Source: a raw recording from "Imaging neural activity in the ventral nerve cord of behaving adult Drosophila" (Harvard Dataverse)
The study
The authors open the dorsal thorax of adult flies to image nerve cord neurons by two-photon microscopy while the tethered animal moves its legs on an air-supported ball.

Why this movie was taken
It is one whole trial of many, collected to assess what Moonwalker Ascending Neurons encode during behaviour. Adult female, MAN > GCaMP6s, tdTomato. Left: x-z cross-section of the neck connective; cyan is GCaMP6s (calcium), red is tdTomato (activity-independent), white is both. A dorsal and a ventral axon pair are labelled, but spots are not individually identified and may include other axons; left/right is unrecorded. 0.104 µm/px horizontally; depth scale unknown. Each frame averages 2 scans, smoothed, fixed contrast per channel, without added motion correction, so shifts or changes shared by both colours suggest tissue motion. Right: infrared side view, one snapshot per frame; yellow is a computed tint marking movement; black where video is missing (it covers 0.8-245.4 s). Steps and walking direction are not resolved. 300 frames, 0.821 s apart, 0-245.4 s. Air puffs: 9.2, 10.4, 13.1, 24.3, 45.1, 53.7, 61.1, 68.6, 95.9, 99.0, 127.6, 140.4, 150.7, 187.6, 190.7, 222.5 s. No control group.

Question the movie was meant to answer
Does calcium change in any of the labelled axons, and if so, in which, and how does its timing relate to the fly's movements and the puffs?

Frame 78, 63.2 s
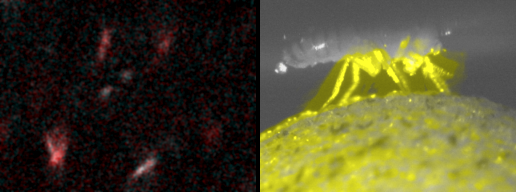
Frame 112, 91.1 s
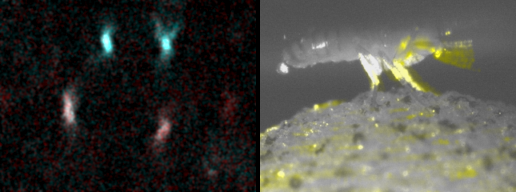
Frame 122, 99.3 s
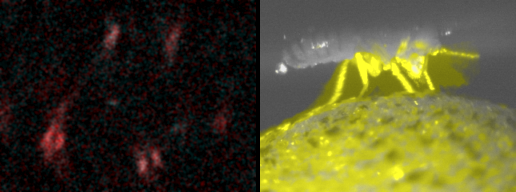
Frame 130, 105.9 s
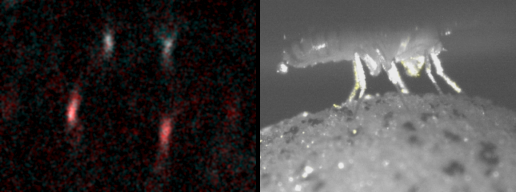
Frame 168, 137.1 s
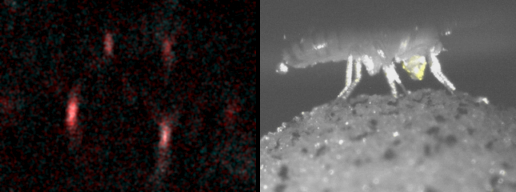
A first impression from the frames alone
The dorsal pair fires in synchronous episodes that select part of the movement, often beginning in a gathered or arched leg posture. Seen: both dorsal axons become GCaMP6s-dominated together in about thirteen episodes. They stay tdTomato-dominated through most of the first 32 s, through 54-59 and 69-75 s, and through 210-217 s, although the legs and ball move hard. High-signal snapshots often show gathered or arched legs (34.5, 91.1, 153.5, 155.9, 160.9 s), while several quiet running snapshots show an extended hind leg and a streaked ball (6.6, 62.4, 69.8 s). There are counterexamples: an extended hind leg with high signal at 83.7 and 204.4 s, a streaked ball with high signal at 48.4 and 202.7 s, and gathered legs with low signal at 240.5-245.4 s. Established: tdTomato does not report activity, so a change in marker balance reflects calcium rather than displacement. Inference: the pair reports a particular action, such as pushing or braking the ball or a brief change of walking direction, and not locomotion or static posture.

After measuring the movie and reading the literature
Paired ascending neurons fire during some movements only
In one fly, two matched nerve fibres running from the nerve cord to the brain lit up together in 14 bursts, all while the ball was moving but not in every movement, and at 8 of the 14 the ball dipped, which fits the source paper's own report that these neurons fire when the fly pushes down on the ball.

What could not be tested comes first. With one side-view snapshot per 0.82 s, ball direction and leg strokes are unresolved, so no episode is directly shown to be a push.

What is seen: the two dorsal axons brighten together in calcium while their activity-independent marker stays level. Their left-right ratio correlation is 0.97 and the ventral axons follow weakly, so tissue motion, focus or the two-scan averaging do not explain the episodes. There are 14 episodes. All 14 begin on moving frames, yet 3 of 13 movement bouts and the first 32 s of movement pass without a comparable rise. Air puffs do not predict onsets.

The posture claim holds in this fly, at onset only. The hindmost leg point is about 9 px further forward than at time-shifted moving frames, and most onset snapshots show gathered or arched legs. Once calcium is high the difference is 2.5 px. It did not repeat in either other fly where it could be measured. The reader's streaked-ball contrast was not supported in this fly.

As a physical sign of pushing I measured ball height. The air-supported ball dipped by more than 3 px at 8 of 14 onsets, against 5% of low-calcium moving frames. A second onset definition gave 8 of 15. The dip is not simply the start of movement: 7 of 10 mid-bout onsets had it, and 0 of 9 bout starts without an onset. Against this, 6 of 14 onsets lacked it, and in the other three flies it appeared at 1 of 16, 3 of 12 and 3 of 11 onsets, with no fly significant under both definitions. The dip therefore supports pushing in this trial and does not establish a general rule.

Synchronous transients do repeat, in 3 of 3 other flies, but selectivity varies: signal is high in 34%, 43%, 63% and 80% of moving frames. General locomotor drive remains possible in the last two.

The main result is already in the source paper: left-right dMAN correlation of 0.96 in five flies, events locked to rapid anterior-posterior ball rotations against shuffled controls, and flies extending all six legs to push on the ball. A 2023 screen links MANs to pushing and backward walking, and a 2024 study describes a different ascending type active at ball-pushing or grooming. Pushing is the published member of the reader's list; braking and reversal cannot be separated from it here. What is left is a modest one-fly description of ball dip and gathered legs at onset. Whether the neurons cause, copy or sense the act is untested.

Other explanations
1. Backward walking or a change of direction: about 35% likely to contribute to some episodes. For: MANs are linked to backward walking in activation work described in the source and in the 2023 screen. Against: the paper singles out pushing. Not testable here.
2. General locomotion or arousal: about 15% as a sufficient account. For: signal high in 80% (170521 fly4) and 63% (170517 fly2) of moving frames. Against: silent moving bouts in this trial (3 of 13) and 170517 fly1 (3 of 12), and no dip at 9 of 9 bout starts without an onset.
3. Static gathered posture: about 3%. Against: gathered legs with low signal at 240.5-245.4 s, and the difference is mostly confined to onset and did not repeat.
4. Air-puff response: about 3%. Against: chance-level alignment, and similar transients in two movies without puffs.
5. Tissue motion, focus or averaging artefact for the calcium: about 2%. Against: tdTomato flat relative to green and ventral axons weakly correlated. Averaging 2 scans can double or bend a moving axon (seen) but treats both colours alike.
6. Dip caused by legs or ball blur at the edge: about 15%. For: the edge is thresholded in single snapshots. Against: front and rear edges drop together, and the lowered ball is visible in frame 188.

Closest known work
PMC6197219 (opened): nearest; same dataset and same main result. It used ball-rotation sensors across 5 flies; this check used ball height and leg position in 4 movies. What is left as new is only the ball-height and gathered-leg description in one fly. PMC10076225 (opened): MANs encode pushing and backward walking more prominently, forward walking more weakly. PMC11446846 (opened): a different ascending type (BRK), active at ball-pushing or grooming, arrests stepping. PMC7710706 (search abstract only): MDN targets for backward walking; no MAN recording in the abstract. Bidaye 2014, the activation study cited in the source, was not opened.

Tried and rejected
Puff locking: chance level. Gathered posture across flies: did not repeat; in 170517 fly2 the proxy jumped to values near 33 px, off the legs, and was discarded. Ball dip across flies: weakened or lost with a second onset definition; my earlier unmatched test made it look clear in 170517 fly1 (p = 0.002), and I no longer rely on that. Ball edge whenever the signal is high: a small shift in this fly only (0.08 vs -0.6 px, p = 0.002), none in three. Streak as a marker of high signal: not significant in three movies, lower in 170517 fly1 (p = 0.02), so 'streaked ball means quiet' is not supported in this fly (0.26 high vs 0.21 low). Streak time-shift z undefined because the first frame is black in three movies. Conversely, all 11 dips during movement in this fly occur with raised calcium, but so do 5 of 5, 12 of 12 and 6 of 7 in the others, where high signal is common; no chance level was computed for this. Ventral axons have their own transients, such as the right one around 147-151 s. Several measures were tried without correction.

